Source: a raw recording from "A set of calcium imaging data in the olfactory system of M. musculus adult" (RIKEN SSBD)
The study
Two-photon GCaMP imaging in living mice of sensory neuron cell bodies, their axon terminals in olfactory bulb glomeruli, and mitral/tufted cells, comparing activity during nasal airflow (natural breathing, artificial sniffing or continuous flow) and during odors at several dilutions.

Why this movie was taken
It is one recording of many in an odor series. A tracheotomized mouse expressing GCaMP3 (brighter when calcium rises) is imaged in the olfactory bulb; the signal is inferred to be mitral/tufted dendrites in glomeruli. Butyric acid 1:100 (inferred from the label) is given for 12 s, with onset inferred at about 55 s, not recorded. Artificial sniffing is inferred at one cycle per 0.6 s, without a breathing trace. Both panels show the same 370 x 24 µm strip, 0.66 µm per pixel. Top: fluorescence, lightly smoothed. Bottom: blurred dF/F against the mean of 48-53 s; black no change, red to yellow to white increase, blue to cyan decrease. 275 frames, 0.102 s apart, each the mean of 3 scans, cover 48.0-75.8 s of an 81 s recording. No motion or bleaching correction.

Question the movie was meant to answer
Does fluorescence in this strip change around the odor period or with the sniff cycle, and if so where, when and in which direction?

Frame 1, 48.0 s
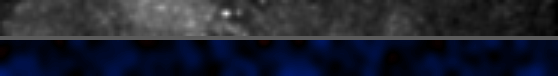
Mitral and tufted cells, the output neurons of the olfactory bulb, are probably what we are watching, through the GCaMP3 in their dendrites. Each sends a primary dendrite into one glomerulus, where sensory axons carrying a single receptor type release glutamate. Excitation raises dendritic calcium and brightens GCaMP3, while local inhibitory interneurons can push activity below its resting level. In other work, airflow alone also drives sensory neurons, partly through their mechanical sensitivity, so sniffing can pace the bulb without odor. The tracheotomy separates nasal airflow from breathing, and butyric acid, expected at about 55 s, will test what odor adds to that rhythm.

For now the tissue is in its pre-odor state. The brightest neuropil, a patch about 60 µm across, is probably part of a glomerulus, with a small, intense spot at its edge that could be a cell body or process. Brightness here reflects indicator level and dendrite density as well as calcium, so it does not mark the most active glomerulus. Calcium signal sits slightly below the 48-53 s mean along most of the strip, with no glomerulus standing out. That could be a trough in the sniff cycle, slow drift or noise; one frame cannot separate them.

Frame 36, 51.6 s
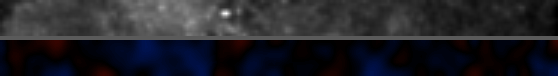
Before any odor, the mitral and tufted dendrites already follow a weak rhythm at the presumed sniff rate. No glomerulus enters a sustained rise or fall, but from 48.0 to 51.6 s calcium signal swings about 3% above and below its mean in the far-end and middle neuropil, repeating every 0.6 s. The below-mean state at 48.0 s is one trough of this cycle. The likely cause is nasal airflow pulling odorless air over sensory neurons, which drive the bulb once per sniff; in other work bulb output neurons lock to sniffing without added odor (PMC7378796). Summed spontaneous firing would not keep such regular time.

The rhythm is uneven, only about 2% in the brightest neuropil and in the dim neuropil farthest from it, so a plain laser fluctuation fits poorly. Glomeruli probably differ in how strongly airflow drives them. GCaMP3's slow decay blunts the swing, so the firing behind it is probably sharper. The intense spot and outlines hold their positions, though slight axial movement in time with airflow cannot be excluded without a breathing trace.

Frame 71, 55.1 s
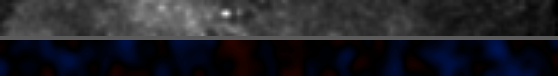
The mitral and tufted dendrites are still in their airflow-paced, pre-odor state, and at 55.1 s, about when butyric acid is expected, no glomerulus has begun a clear response. That is not yet a failure to respond: the onset time is inferred, and odor must reach the epithelium, be transduced and cross the glomerular synapse before GCaMP3, itself slow, brightens.

The most coherent activity is the same 0.6 s pulsing, about 3-4% either side of the mean at the far end and in the middle zone, with one larger far-end pulse of about 10% at 53.7 s. Pulse size therefore varies although the timing holds, perhaps because sensory input or the local excitability of the dendrites fluctuates from sniff to sniff.

The brightest neuropil behaves differently. It drifts from slightly low at 51.6-52.2 s to about 3% above the mean between 53.3 and 54.0 s, then returns, with only a weak sniff rhythm on top. Slow spontaneous activity or a slight focus shift could produce that wave. Both the pulses and the wave form the baseline any odor response must exceed.

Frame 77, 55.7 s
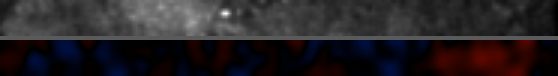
Dendrites in one glomerulus-sized territory may be starting to respond to butyric acid. At 55.7 s calcium signal rises about 6% across about 70 µm of dim neuropil, far from the brightest patch, while the rest of the strip stays mixed. The same dendrites were at baseline at 55.6 s, so the step took about one 0.1 s frame. Sensory axons of one receptor type releasing glutamate together would excite the dendrites sharing their glomerulus in just this confined way, and a delay of roughly 0.7 s after the inferred onset suits odor delivery and transduction. It is still a single frame, and low resting fluorescence inflates dF/F here, so persistence is the test.

Just before, most of the strip dipped at 55.2 s and rose slightly at 55.5 s, one more turn of the 0.6 s rhythm seen since the start and probably paced by airflow. The new rise is different: it comes as that swing wanes, is confined to one territory, and exceeds this territory's earlier pulses of about 2%.

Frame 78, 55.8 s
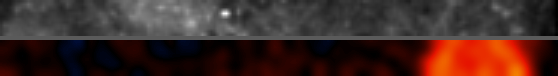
The mitral and tufted dendrites of one glomerulus are now responding strongly, probably to butyric acid. Within one 0.1 s frame, the faint calcium rise at 55.7 s grew several-fold across the same roughly 70 µm territory. Raw fluorescence there also brightens, so the rise is not just dF/F inflated by a dim baseline. The unchanged spot and bright neuropil make a focus shift or laser change unlikely.

The whole territory rises almost together, as expected if many sensory axons carrying one receptor type release glamatergic input within a single sniff, and shared excitation between sister dendrites probably tightens that synchrony. Its rounded, sharp border fits a slice through one glomerulus. Calcium signal is somewhat higher toward the flanks than in the middle, perhaps because dendrite density or resting brightness differs.

Dendrites elsewhere stay within baseline flicker, with no clear spread of excitation or surrounding suppression yet.

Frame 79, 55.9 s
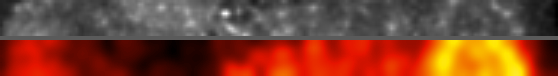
Excitation now extends well beyond the first glomerulus. At 55.9 s calcium signal rises across roughly 140 µm of neuropil between that glomerulus and the intense spot, and separately at the far end of the strip, while the first glomerulus climbs further, still strongest at its flanks. Butyric acid at 1:100 is probably strong enough to drive several receptor types, the most sensitive glomerulus leading and others following within the same sniff. The patchy middle zone lacks the first glomerulus's clean border, so it may hold several glomeruli, or dendrites and out-of-focus neuropil between them.

Dendrites in the brightest neuropil stay near baseline, without suppression. Their input may be poorly tuned to this odor or offset by inhibition, though high resting fluorescence also dilutes dF/F. Their quiet argues against a laser change, but fine processes newly visible beside the spot leave a small focus shift possible, and video compression may exaggerate the suddenness. The lead is only one or two frames, so persistence must confirm the wider recruitment.

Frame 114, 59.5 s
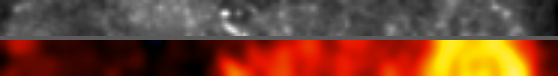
The responding dendrites pulse once per presumed sniff. Six calcium pulses about 0.6 s apart peak between 56.0 and 59.1 s in every responding zone, with the first glomerulus peaking in the same frame as the others or one frame ahead. Each inhalation probably brings butyric acid onto the epithelium, and release and calcium fall back between sniffs.

The zones separate in how well they sustain this drive. The second pulse, at 56.6-56.7 s, is the largest: about 110% above baseline in the first glomerulus, 100% in the middle zone and 70% at the far end. By the sixth, the first glomerulus still reaches 96%, the middle zone about 60% and the far end 36%, its troughs near 10%. Sensory neurons may be adapting; in other work glomerular habituation after prolonged odor was traced to the periphery (PMC4585128). Inhibition from periglomerular interneurons could add to it, and GCaMP3 saturation could hide part of the first glomerulus's loss.

A curved process beside the intense spot pulses in place, favoring calcium over the focus shift I considered. The brightest neuropil also pulses, up to 26% at 56.7 s and about 10% later, through weak input of its own or scattered light.

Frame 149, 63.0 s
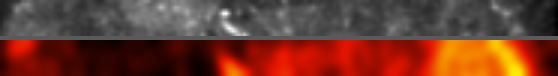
Sniff-paced odor drive continues, and the zones now adapt at different rates. Six more pulses, about 0.6 s apart, run from 59.6 to 62.7 s in all responding dendrites. In the first glomerulus their peaks decline gradually from about 93% to 85% above baseline and the troughs from 60% to 50%, without an abrupt step. That slow slide suits sensory adaptation or gradually building inhibition better than any sudden change in odor delivery. The flank farther from the intense spot keeps the larger signal, so dendrites there may receive stronger input, though uneven resting brightness could exaggerate it.

The middle zone weakens to about 45% at 61.5 s and recovers to 53% by 62.7 s, and the far end grows, from 33% to 41%. Their drive is therefore not simply running down; waning local inhibition or facilitating sensory release could rebuild it, and in other work glutamate input to these dendrites both adapts and facilitates over successive inhalations (PMC8059884).

The brightest neuropil still pulses weakly. Its peaks sink to about 5% near 61-62 s and return to 10% by 62.8 s, with troughs at baseline, so suppression below rest is not evident.

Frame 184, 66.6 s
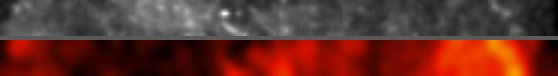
The odor response holds in a slowly adapting, sniff-paced state. Six further pulses run from 63.2 to 66.3 s. Peaks in the first glomerulus ease from about 79% to 71% above baseline, and its low level at 66.6 s is a trough of about 40%, the latest in a gradually deepening series, rather than a sudden loss. Sensory adaptation, growing local inhibition or both could make each sniff a little less effective. The flank farther from the intense spot again keeps the most signal.

The weaker zones follow another course. Both peak again at 63.9 s, the middle zone at about 55% and the far end at 46%, then decline to about 43% and 36% by 66.3 s. That slow hump, riding on unbroken pulses, is absent from the first glomerulus. It argues against one common gain change and suggests that drive or inhibition is set separately in each glomerulus. The curved process follows a similar late decline.

The brightest neuropil pulses at about 10-14%, returning close to baseline between pulses. It is recruited only weakly by this odor, if the signal is its own, and shows no convincing inhibition.

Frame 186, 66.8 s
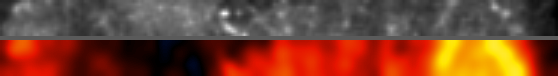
The next odor pulse begins in the first glomerulus, and the other responding dendrites follow. Calcium signal there climbs from a trough of about 40% above baseline at 66.6 s to 58% at 66.7 s and 71% at 66.8 s. The middle zone and far end are still at or below their own trough levels at 66.7 s and only begin rising at 66.8 s. A fresh sniff probably delivers butyric acid again, exciting the glomerulus with the most sensitive or fastest input about one frame, 0.1 s, before the rest, the order seen when the odor response began. In other work glomeruli activated earlier in a sniff are thought to have receptors of higher affinity, and tend to respond more strongly (PMC12236928), both consistent with this one.

The near flank, with a thin process brightening in it, almost catches up with the far flank, so its dendrites can still be driven strongly late in the odor. The brightest neuropil is instead still falling toward its trough, near 2%, so the zones are out of step. A laser change would move them together.

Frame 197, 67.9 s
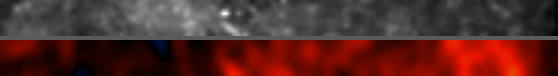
The mitral and tufted dendrites complete two more pulses of the unbroken sniff-paced series, with the first glomerulus leading each. It peaks at 66.8 and 67.4 s, while the middle zone and far end peak about one frame later, at 66.9 and 67.5 s. In the trough between, the first glomerulus keeps about 44% above baseline and the others about 20%, and it is climbing again by 67.3 s while the others are still low. The most sensitive or fastest input probably arrives first in each sniff. That repeated lead is hard to explain by laser change or by tissue moving as a whole. The brightest neuropil swells by about 10% slightly after each peak.

These are the nineteenth and twentieth pulses since 56.0 s, which fits a 12 s exposure at one sniff per 0.6 s.

By 67.9 s all zones sit well below the troughs of the preceding cycles or close to leaving them, the first glomerulus at about 26%. Odor may be clearing, although the next pulse is only just due.

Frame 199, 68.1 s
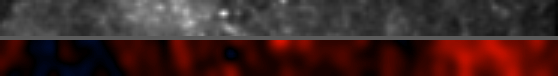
The responding dendrites lose their odor drive. After twenty regular pulses, the first glomerulus should have peaked again near 68.0 s and the middle zone and far end by about 68.1 s, but none does. Instead, calcium in the middle zone falls to about 7% above baseline, the curved process dims, and parts of the far end slip just below baseline. The first glomerulus decays smoothly from 26% to 18% and stays excited. Against so steady a series, one missing pulse is good evidence that the sniff arriving now carries little odor. The response has lasted about 12 s since 55.7 s, matching the exposure, so the effective odor period ends nearer 67.7 s than the inferred 67 s.

As butyric acid thins, weakly tuned inputs should fail first while a sensitive glomerulus keeps some drive; its larger response also leaves more calcium to clear through slow GCaMP3. The far-end dip could be the start of suppression, but it is faint.

A spot at the strip's edge brightens while its neighbors fade. It could be a dendrite or process that outlasts the odor, or slight tissue movement.

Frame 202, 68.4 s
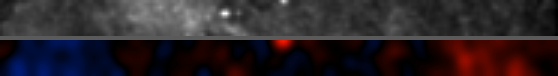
The odor response has collapsed, and the far-end dendrites now drop below their resting calcium. From 68.1 to 68.4 s the faint dip there deepens to about 6% below rest and joins into one territory about 70 µm across, roughly a glomerulus wide. Unlike the troughs of the earlier air rhythm, it stays in place without an upswing. These dendrites had an airflow-paced resting drive to lose. Either inhibition outlasts the excitation, or adapted sensory neurons briefly release less glutamate than before the odor; in other work, suppressed mitral/tufted calcium nearly always came with reduced glutamate input (PMC8059884). This movie cannot separate the two.

Calcium in the middle zone reaches baseline and is also flat. The first glomerulus fades to about 10% above baseline, with no delayed pulse, which strengthens the case for odor clearing. Its far flank, earlier the strongest, falls to the level of the rest, and the most persistent signal lies inside the glomerulus, toward its nearer side.

The brightest neuropil stays at about baseline, arguing against a laser change. The strip-edge spot stays bright, however, so a slight tissue shift could contribute.

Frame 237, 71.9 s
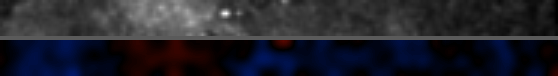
The first glomerulus loses the rest of its odor excitation, and the brightest neuropil, hardly recruited by odor, rises instead. The first glomerulus decays to about baseline by 69.7 s, the last signal coming from a small region inside it. A decay over one to two seconds fits odor clearing plus slow GCaMP3 decay, with no rebound.

The brightest neuropil rises in bursts, about 10% at 68.8 s and 16% at 69.3 s, then 5-8% until about 71 s. The second burst exceeds nearly all its pulses during odor. Release from inhibition imposed by the odor-driven glomeruli could cause this, or offset-responding cells, which other work finds among neurons around glomeruli (PMC3578271). Other trials of this odor show a similar, variable late rise, so random focus drift is unlikely.

The far end stays about 4% low, but weak 0.6 s pulsing returns there and in the middle zone, so airflow again paces the dendrites from a lowered level. Lingering inhibition or adapted sensory neurons could lower it. A thin middle-zone process stays bright from about 68.6 to 70 s, probably one dendrite's late activity, and the strip-edge spot brightens to about 69 s, then dims.

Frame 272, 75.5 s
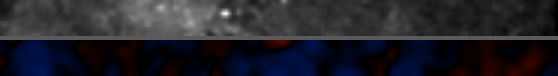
The mitral and tufted dendrites have settled into a post-odor state that again follows the presumed sniff rhythm. From 71.9 to 75.5 s there is no second odor response or strong rebound, but weak pulses recur every 0.6 s, about 3% either side of the local mean at the far end, 2% in the middle zone and slightly less in the first glomerulus, much as in odorless air before the stimulus. The first glomerulus swings around or just above baseline, so the faint patches seen there from 73.8 s probably include the crests of this rhythm.

The far end still averages 2-3% low about seven seconds after its dip began, with airflow pulses riding on that lowered level. Inhibition could have started the undershoot, but its duration makes lasting sensory adaptation, slow focus drift or bleaching increasingly plausible. Uniform bleaching alone fits poorly, because other regions reach or exceed baseline.

The brightest neuropil returns to about baseline by 72.6 s, then swells by 7-8% at 74.1-74.8 s and falls again. Like its slow wave before the odor, this is probably fluctuating spontaneous or airflow-driven activity, or slight focus movement. The strip-edge spot remains raised.

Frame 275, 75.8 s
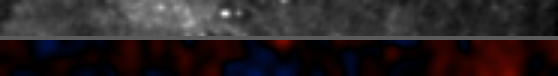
The mitral and tufted dendrites end the movie on the upswing of one more airflow-paced pulse. Calcium signal is at its low at 75.6 s, with the far end about 7% below rest, and rises across most of the strip by 75.8 s, as the 0.6 s rhythm of the preceding seconds predicts. The next crest would fall about 0.1 s later, so the pulse is cut off.

The first glomerulus ends highest, at about 6% above baseline, with scattered raised patches merging to fill most of its territory. Its dendrites may have recovered their airflow drive or keep a little residual odor input, but the excess over its other post-odor pulses is small and its dim baseline inflates dF/F. It does not clearly lead this time: the far end and middle zone also begin to climb at 75.7 s. The head start it had with butyric acid is therefore probably a feature of odor drive rather than of airflow.

The far-end dip largely lifts within two frames, so bleaching is unlikely to account for this swing; sniff-phased input on a lowered level fits better.

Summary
In the olfactory bulb, sensory axons carrying one receptor type converge on a glomerulus and excite mitral/tufted dendrites, while local interneurons restrain them. The GCaMP3 signal here is inferred to come from those dendrites. In odorless air, from 48.0 to 55.6 s, they already pulsed weakly every 0.6 s, by about 2-4% either side of the mean. At 55.7-55.8 s calcium rose sharply across one territory about 70 µm wide, probably a glomerulus; by 55.9 s a middle zone and the strip's far end had joined. Twenty pulses 0.6 s apart followed, the second the largest. Pulse peaks in the first territory declined gradually from about 110% to 70%, without abrupt steps; the middle zone fell from about 100% to 50% and the far end from 70% to 35-45%, with a partial recovery around 64 s. The brightest neuropil pulsed only weakly. The last pulse peaked at 67.4-67.5 s and the next failed. The first territory reached baseline by about 69.7 s, the far end fell slightly below it, and the brightest neuropil rose briefly at 68.8-71 s. Weak airflow-paced pulsing then continued to the end.

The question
Answered for change around the odor, and for rhythm at the presumed sniff interval. Fluorescence increases most in the first territory, and less in the middle zone and far end, for about 12 s from 55.7 s; the far end then averages about 2-4% low. A 0.6 s rhythm is present before, during and after odor, several-fold larger with odor. It is strong in three other trials of the same odor. True locking to airflow still needs a breathing trace, slight axial movement could add to the weak rhythm in air, and without a blank trial odor causation is inferred.

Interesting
1. The first territory leads the middle zone by about 0.1 s within each odor sniff, but not in air, where the lead is at most about 10 ms. The same holds in three other trials. Odor thus seems to advance this glomerulus's phase, perhaps through higher-affinity input. I am fairly sure of the shift, less of its cause, since larger responses rise sooner and indicator saturation can move a peak. Test it with faster scans, several dilutions and a breathing trace.

2. The far end is excited by odor, then falls below baseline from about 68.2 s for some seven seconds, while its airflow pulses return on the lowered level. The dip recurs in two other trials and is weak and brief in a third. Lingering inhibition or adapted sensory input could explain it. My confidence is moderate in the dip, low in its cause. Test it with blank trials, local GABA receptor block and imaging of glutamate release.

3. The brightest neuropil, barely recruited by odor, rises by up to 16% one to two seconds after the last pulse; a variable late rise recurs in other trials. Release from inhibition or an offset response is possible. My confidence is low to moderate, since slight tissue movement remains possible. Test it with motion-corrected volumes and several odor durations.

